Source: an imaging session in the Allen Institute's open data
# A few loud cells for each picture, a faint stir with each eye movement: upper visual cortex in a well-practised mouse

After 31 earlier sessions with the same eight photographs, this patch of mouse visual cortex gave them little room. Of 391 excitatory neurons, 62 responded strongly to particular pictures and were enough to tell which was showing. Half of those fired mainly after their picture had left the screen. The other 329 carried only faint traces of the pictures and grew hardly busier at a change, although changes were what earned the mouse its water. Yet their low rate of activity briefly tripled when the mouse moved its eyes.

The animal held a surprise too. By its score it missed most changes. Its legs show that it often noticed them and was simply late with its tongue.

## The circuit and the experiment

Excitatory neurons in layer 2/3 of primary visual cortex combine visual input from layer 4 with local excitation, local inhibition and long-range signals about movement and arousal. They pass the result to higher visual areas. The cells here lay 175 micrometres deep in a 131-day-old male mouse and were imaged 31 times a second for 75 minutes. Cells that never lit up would mostly have gone uncounted.

They contained GCaMP6s, a sensitive but slow calcium indicator. A calcium transient, probably a burst of spikes, took roughly 1 to 1.5 seconds to fall by half. Response sizes and timings for single flashes allow for that slow decay. The neuropil, the mesh of axons and dendrites between cell bodies, gives a separate measure of pooled local activity.

The mouse was head-fixed on a running disc. A photograph appeared for a quarter of a second, followed by half a second of grey, and repeated until another replaced it. Licking between 0.15 and 0.75 seconds after a change earned water, while licking beforehand postponed the change. Sham changes, in which the picture stayed the same, measured guessing. A few flashes were omitted. Five minutes of grey screen came before and after the hour-long task, and ten showings of a 30-second film ended the session. All measurements come from this one session; other work is named where it is used.

## 1. Each picture has a small, stable team

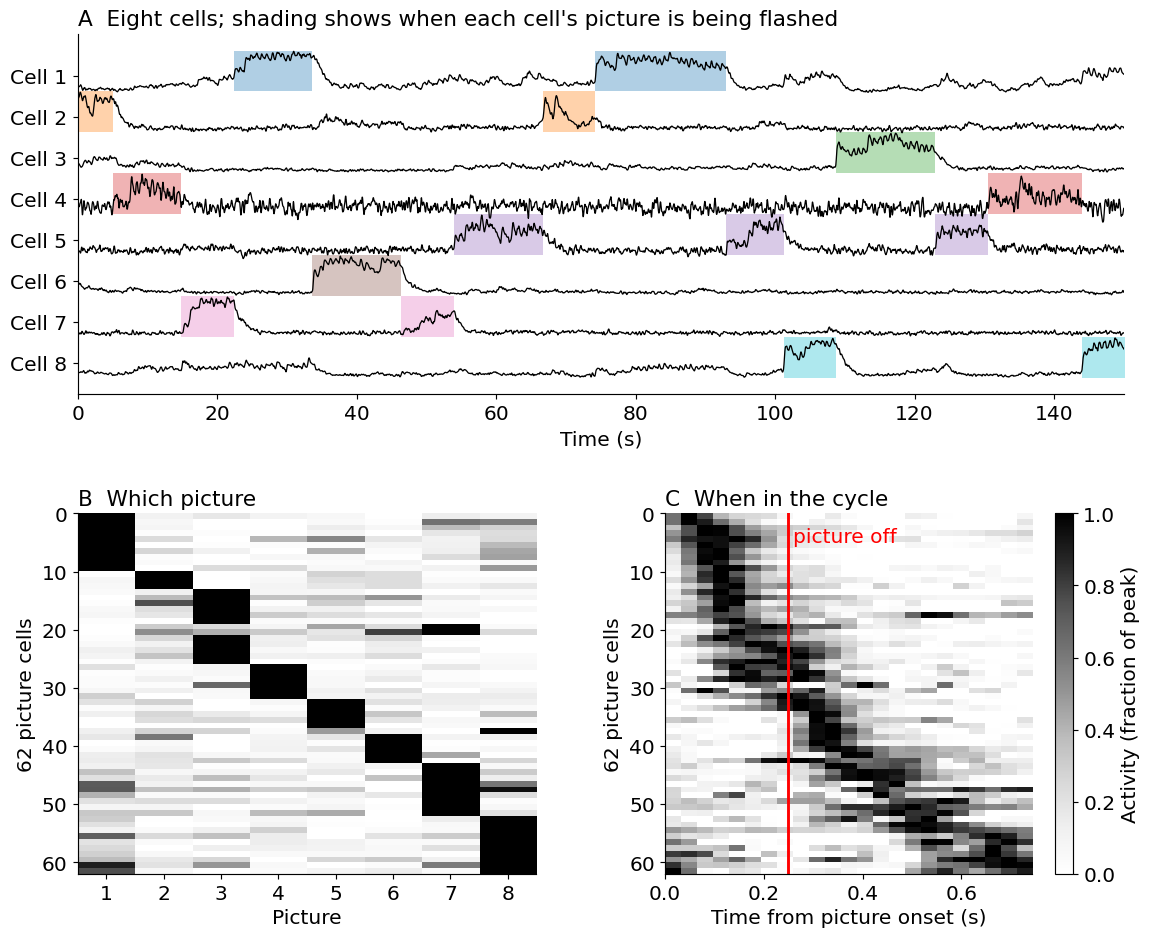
The population was very quiet. During the task the median cell produced one clear transient every three minutes or so, and at any moment only about 2% of cells were clearly above baseline. The median transient raised fluorescence by 28%, while the largest one in a hundred roughly tripled it.

Against this background, 62 cells (16%) were reliably at least 5% brighter during one picture than during a typical one. I call them picture cells. The best behaved almost like switches, turning on when their picture arrived and staying on until it was replaced (panel A). For 52 of the 62, no second picture gave even half the best response. Preferences were stable: 59 cells favoured the same picture in both halves of the hour (panel B shows the second half, ordered by the first), although about a third doubled or halved in strength. Each picture had between 3 and 11 cells, with no detectable clustering in the tissue.

On held-out trials, the picture cells identified the picture from a single flash and its following gap 94% of the time, where chance is 12.5%. Adding the other 329 cells brought almost no improvement. Those cells were not blank, however. Their preferences were faint, typically about 1% in brightness, but together they identified 63% of flashes, and 78% when the picture had just changed. This could be weak firing or stray light from the neuropil, which by itself identified 76% of flashes. Nor is the boundary sharp: a 3% criterion admits 100 picture cells and a 10% criterion 39.

Garrett and colleagues (eLife, 2020) found that familiar pictures in this task recruit fewer and more selective excitatory cells than new ones. One likely mechanism, untested here, is strong inhibition that lets only the best-matched cells reach threshold. This session had no new photographs, so it cannot show how much of the sparseness was learned.

## 2. Half of the picture cells fire in the gap

Each picture cell had its own moment in the 0.75-second cycle (panel C above, ordered on one set of trials and shown on another). Thirty-one peaked while the picture was on or just as it ended, 22 of them within 0.2 seconds of onset. Seventeen peaked about 0.3 to 0.45 seconds after onset, as expected of a response to the picture vanishing. Fourteen peaked later still, some just before the next flash was due.

These times were repeatable, agreeing within 0.1 seconds across independent trials for 58 cells. The three groups kept their order whether the mouse ran or stood. About 44% of the picture cells' selective activity fell in the grey gap, or 34–51% under other assumptions about calcium decay. The gap therefore contains fresh firing as well as the indicator's afterglow.

Pictures differed strikingly. All six cells for picture 4 fired early, while all eleven for picture 7 fired after it had disappeared. The mouse nevertheless braked for 22 of 23 changes to picture 7, and its braking was typically well under way by 0.3 seconds. It must have relied on other signals than these late cells, which is a reminder that this patch sees only part of each scene.

Cells peaking just after offset may prefer the reverse of the picture's local contrast, which the return to grey supplies. The later cells may reflect a slower rebound. Funayama and colleagues (PLoS Biology, 2015) recorded a stimulus-selective second depolarisation in mouse layer 2/3 beginning about 0.4 seconds after a very brief flash, though they saw no clear rebound after flashes as long as these. Whatever its cause, late firing keeps the last picture represented until the next arrives. Whether the mouse uses this as a memory is unknown.

## 3. Cortex signals a change whether or not the mouse collects its reward

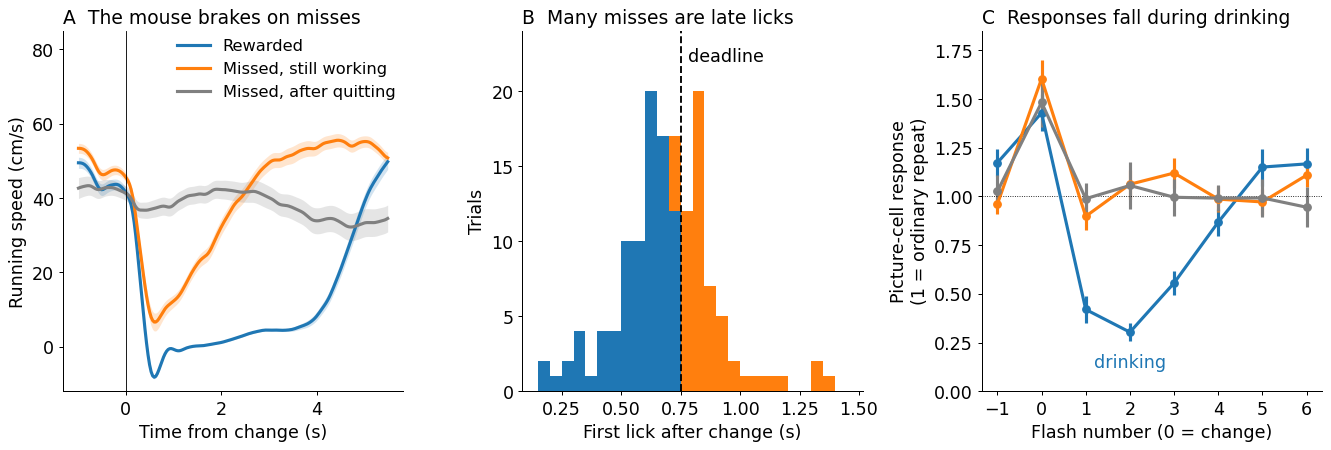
The first flash of a new picture drove the early picture cells about 1.7 times as strongly as a repeat (1.4 to 2.2, depending on the calcium decay assumed), with 26 of 31 showing an increase. Adaptation was finished by the second flash, and responses then held steady through long runs of repeats. The late cells showed no boost overall (0.9 times). Part of that contrast came from the mouse stopping: when it kept running, the ratios were 1.5 and 1.2.

The mouse earned water on 87 of 193 changes during the first 47 minutes, then quit and missed all of the last 72. Its score of 45% while working looks poor beside licks on 28% of sham changes. But this mouse ran at around 50 centimetres a second and stopped before licking. It braked, losing at least half its speed, on 73 of the 100 misses that it entered at a run (panel A). It did so on only 16% of unchanged flashes at matching points in the sequence, and on 8 of 24 sham changes.

Braking was equally prompt on rewarded and missed trials, with speed halved at 0.31 seconds. In 51 of the 106 misses made while working, a lick arrived within one second. The deadline simply cut through the middle of a single spread of reaction times (panel B).

The picture cells treated these outcomes alike (panel C). The new picture's team responded at 1.4 times its repeat level on rewarded changes, 1.6 times on misses and 1.5 times after the mouse had quit. The picture was identifiable on 93%, 97% and 89% of those trials. After quitting, the mouse braked for only 4 of 38 changes met at a run, although the cortical signal was still there.

The boost probably reflects synapses that have recovered while their picture was absent. Hu and colleagues (PLoS Computational Biology, 2021) showed that such adaptation can support this task. The failures of this mouse seem to arise elsewhere, first in the timing of its movements and later in its motivation.

## 4. The circuit goes quiet while the mouse drinks

After a reward the mouse stood and licked for about four seconds while the pictures kept flashing. Over the next three flashes the picture cells gave only 43% of their ordinary response (95% interval 36–51%), reaching a low of 30%. They had recovered by the fifth flash. The drop was widespread, with 51 of the 62 cells responding less than after a miss. Across the whole population, transients fell to about half their average rate, though only about a quarter below the rate just before the change. The neuropil dimmed by 3.5%.

Fatigue after the large change response does not explain this. On misses where the mouse braked and soon ran on, the change response was just as large, and the next three responses were 99% of normal.

Standing still may explain much of it. On 15 late changes when the mouse stood without reward, the same three responses were 59% of normal, too uncertain a figure to separate from drinking. Across all repeated flashes after it had quit, the picture cells responded about half as strongly when it stood as when it ran. The general rate of transients did not fall on those 15 trials, but they came late, when the whole population was busier.

Running is known to raise visual responses in mouse cortex. Drinking probably removes that gain and lowers arousal as well, since pupil area shrank by 13%. The session gives no firm evidence of a signal specific to reward.

## 5. Eye movements stir the quiet cells more than picture changes do

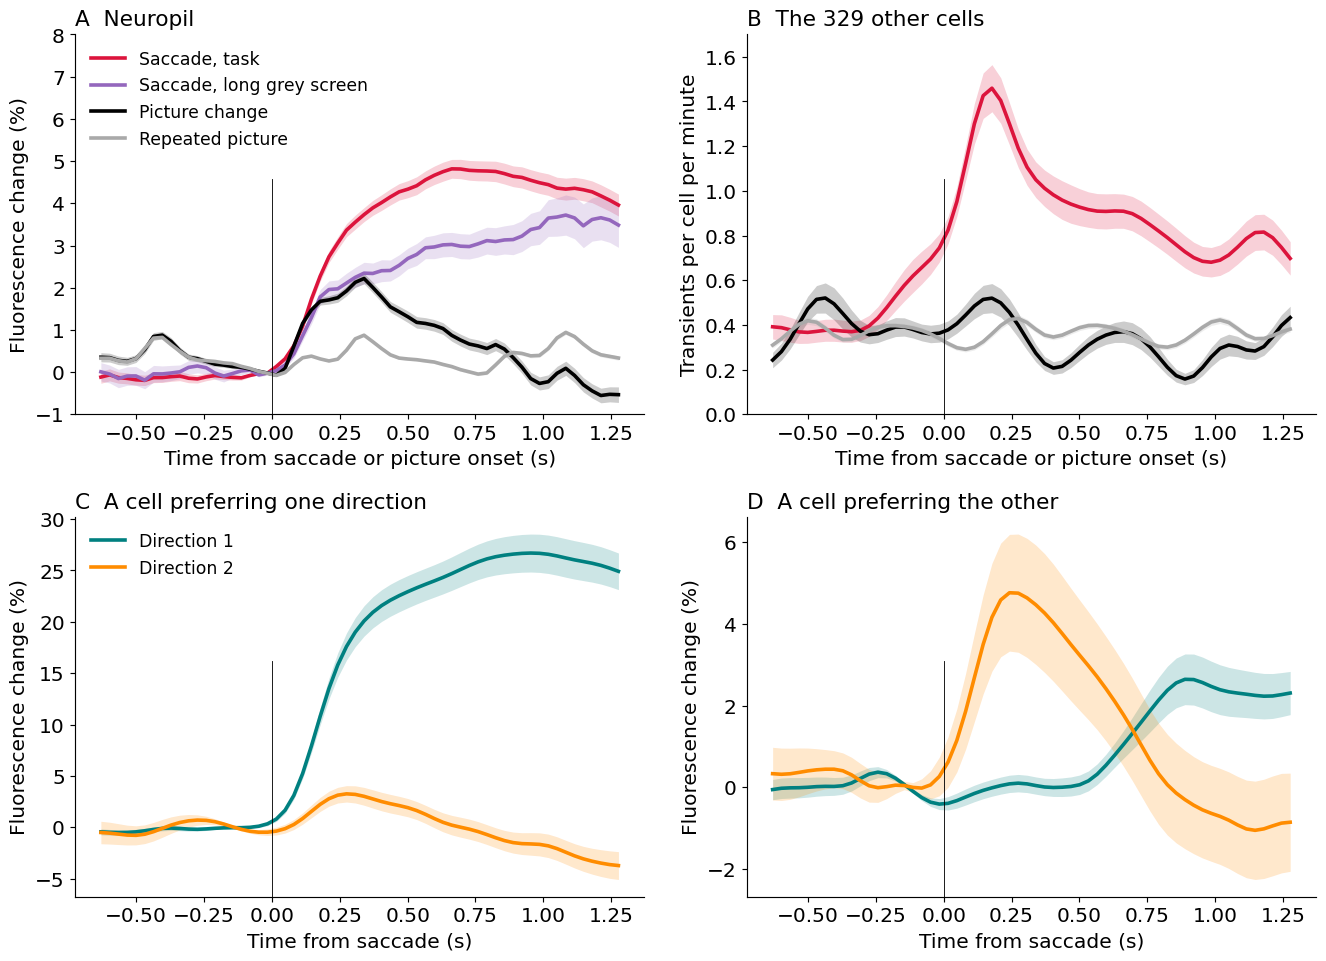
The mouse made 525 detected horizontal saccades, or quick shifts of gaze, about seven a minute. About a third of a second after an isolated saccade in the task, the neuropil had brightened by 3.8%. A picture change gave 2.0% and a repeated picture 0.7% (panel A).

The contrast was sharper in the 329 cells outside the picture teams. In the half second after a saccade, their rate rose from 0.32 to 1.14 transients per cell per minute. After a picture change it went from 0.33 to 0.36 (panel B; transients are timed too coarsely to trust the slight rise before zero). The second following each saccade made up 10% of the task but held 28% of these cells' transients.

The effect was widespread but thin. Each saccade was followed by transients in only about three of these cells, and the cells varied from one saccade to the next. At least 91 cells (23% of the population) brightened reliably, but most by only 1–2%, which stray neuropil light could partly explain. Only a handful reached the 5% required of a picture cell.

Saccades often came as the mouse finished licking and set off running, but neither was the main cause. Starts with a saccade produced 1.03 transients per cell per minute, and starts without one only 0.35. The neuropil also responded to saccades away from any licking (3.1%), when the disc was still (2.8%) and during the long grey periods (2.3%), when there was no picture to sweep across the retina.

Some cells distinguished the two directions (panels C and D). The most striking, itself a picture cell, brightened over the first half second by an average of 16% for one direction and 3% for the other. On the blank screen it did the same, at 17% and 1%. The population revealed direction with 75% accuracy, against a chance level of 50%, and the pattern found in the task carried over to the grey periods (78%). Accuracy fell to 68% once running, brain motion and overall brightness were discounted, so some of the difference reflects accompanying behaviour.

Miura and Scanziani (Nature, 2022) showed that mouse visual cortex receives a direction-specific, non-visual saccade signal from the pulvinar, a nucleus of the thalamus. That input could explain the direction preferences here, and a burst of arousal may add to the general brightening. The screen's edges still move on the retina during grey periods, however, so a visual contribution remains possible.

## 6. Five cells answer omissions, and most of them are also active on a blank screen

When a flash was omitted, the current picture's team mostly fell quiet, to about 23% of its usual activity. Five unusual cells did the opposite, brightening by 5–12% on average before the next picture appeared. Eleven more showed smaller rises. Each of the five rose clearly on 38–54% of the 167 omissions, compared with 8–13% of ordinary cycles. Three began climbing at about the time the flash was due, and two roughly a third of a second later.

They look like detectors of a broken expectation, but the long grey periods suggest something simpler. Three of them responded to omissions more strongly early in the session. During running on the opening grey screen, before any flash had been shown, these were among the ten most active of all 391 cells. The other two responded more strongly late in the session, and reached the top ten on the closing grey screen.

All five were busy during the task as well, however, and four were picture cells. Compared with the neighbouring ten minutes of flashes, three were clearly more active on grey and one about equally so. The strongest omission cell was only half as active on grey. It normally fired at the very end of the gap, and simply carried on when no flash came.

My reading is that these cells fire when the screen is blank, are interrupted by each flash, and escape when the gap lengthens. Garrett and colleagues found that VIP interneurons, which inhibit other inhibitory cells, ramp up during omissions. They could supply that release.

The mouse reacted mainly to the picture's return. It braked on 18% of omissions but on 51% of the flashes that followed them, compared with 10% of ordinary repeats. Those returning flashes drove the picture cells 1.35 times as strongly as usual, close to the response to a real change. This fits the adaptation account, in which a rested picture can pass for a new one. Trial by trial, however, the response was no larger when the mouse was fooled than when it ran on.

## 7. The quiet majority wakes up late, and a film recruits it

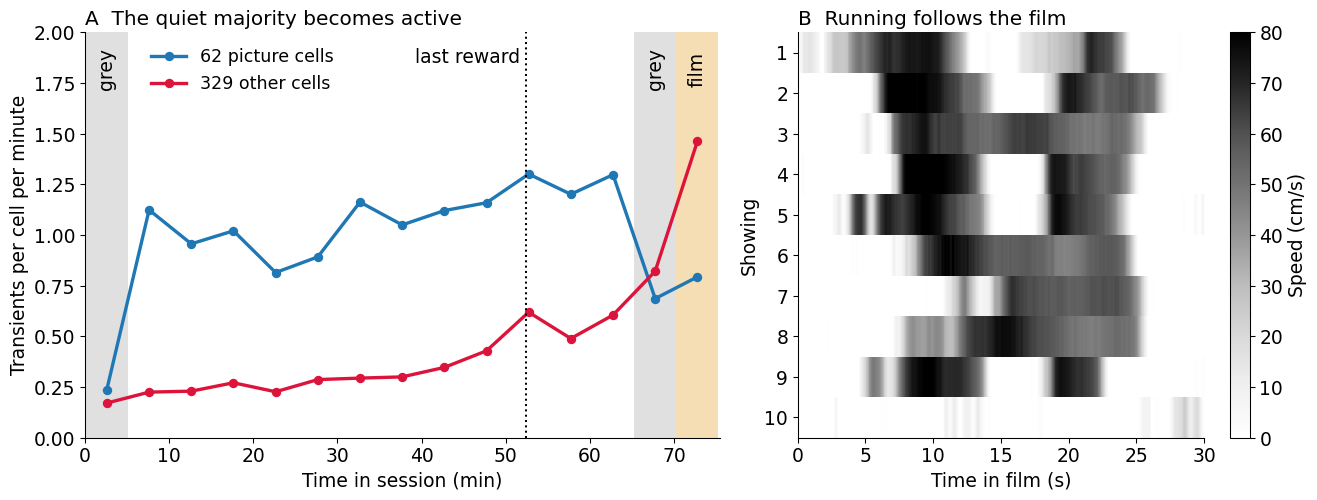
The cells outside the picture teams grew busier, mostly in the second half of the task, from 0.24 transients per minute in its first quarter to 0.57 in its last (panel A). On the closing grey screen they were almost five times as active as on the opening one. The picture cells' response during running grew by only 18% across the task.

Quitting did not look like drowsiness. From the first quarter to the last, pupil area grew by 41% and saccades rose from about four to ten a minute. Extra saccades were not the whole cause, because the rate also climbed during fast running away from them, from 0.20 to 0.36. My guess is that the mouse passed from narrow task focus into restlessness. But over the session baseline fluorescence also rose by 13% and the tissue slid sideways by more than a cell's width, so a drift in focus may contribute.

The film's first appearance set off transients in 85 cells within two seconds and brightened the neuropil by 33%. The busiest two seconds of the task had involved 44 cells, and later starts of the film recruited only 6 to 18. But that first start followed five minutes of grey and coincided with a saccade and fidgeting. An equally large burst came midway through the last showing, as the mouse blinked and shuffled, so such bursts need no new stimulus.

The repeats are better evidence that many quiet cells could see. Across the ten showings, 117 cells (30%) followed the film with sizeable, repeatable responses, and about twice as many met a looser standard. Picture cells were no more likely to do so than the rest: 15 of 62, against 102 of 329. The other cells were now at least as active as the picture cells, although part of their rise had come before the film began.

Unexpectedly, the film also paced the mouse, although no reward was on offer (panel B). In each of the first nine showings it ran, then made its final stop between 22 and 27 seconds into the clip. Its speed profiles matched across showings better than in any of 2,000 time-shifted comparisons. Some apparent film responses could therefore be responses to movement, although the most reliable cells lost little reliability when running, gaze and pupil size were discounted.

Many cells that were nearly silent during the task could thus answer the right scene, at least in the excitable state that ended the session. This patch of cortex held small, dependable teams for eight still pictures, turned them down when the animal stopped, stirred faintly when the eye moved, and drew on many other neurons for a moving scene.

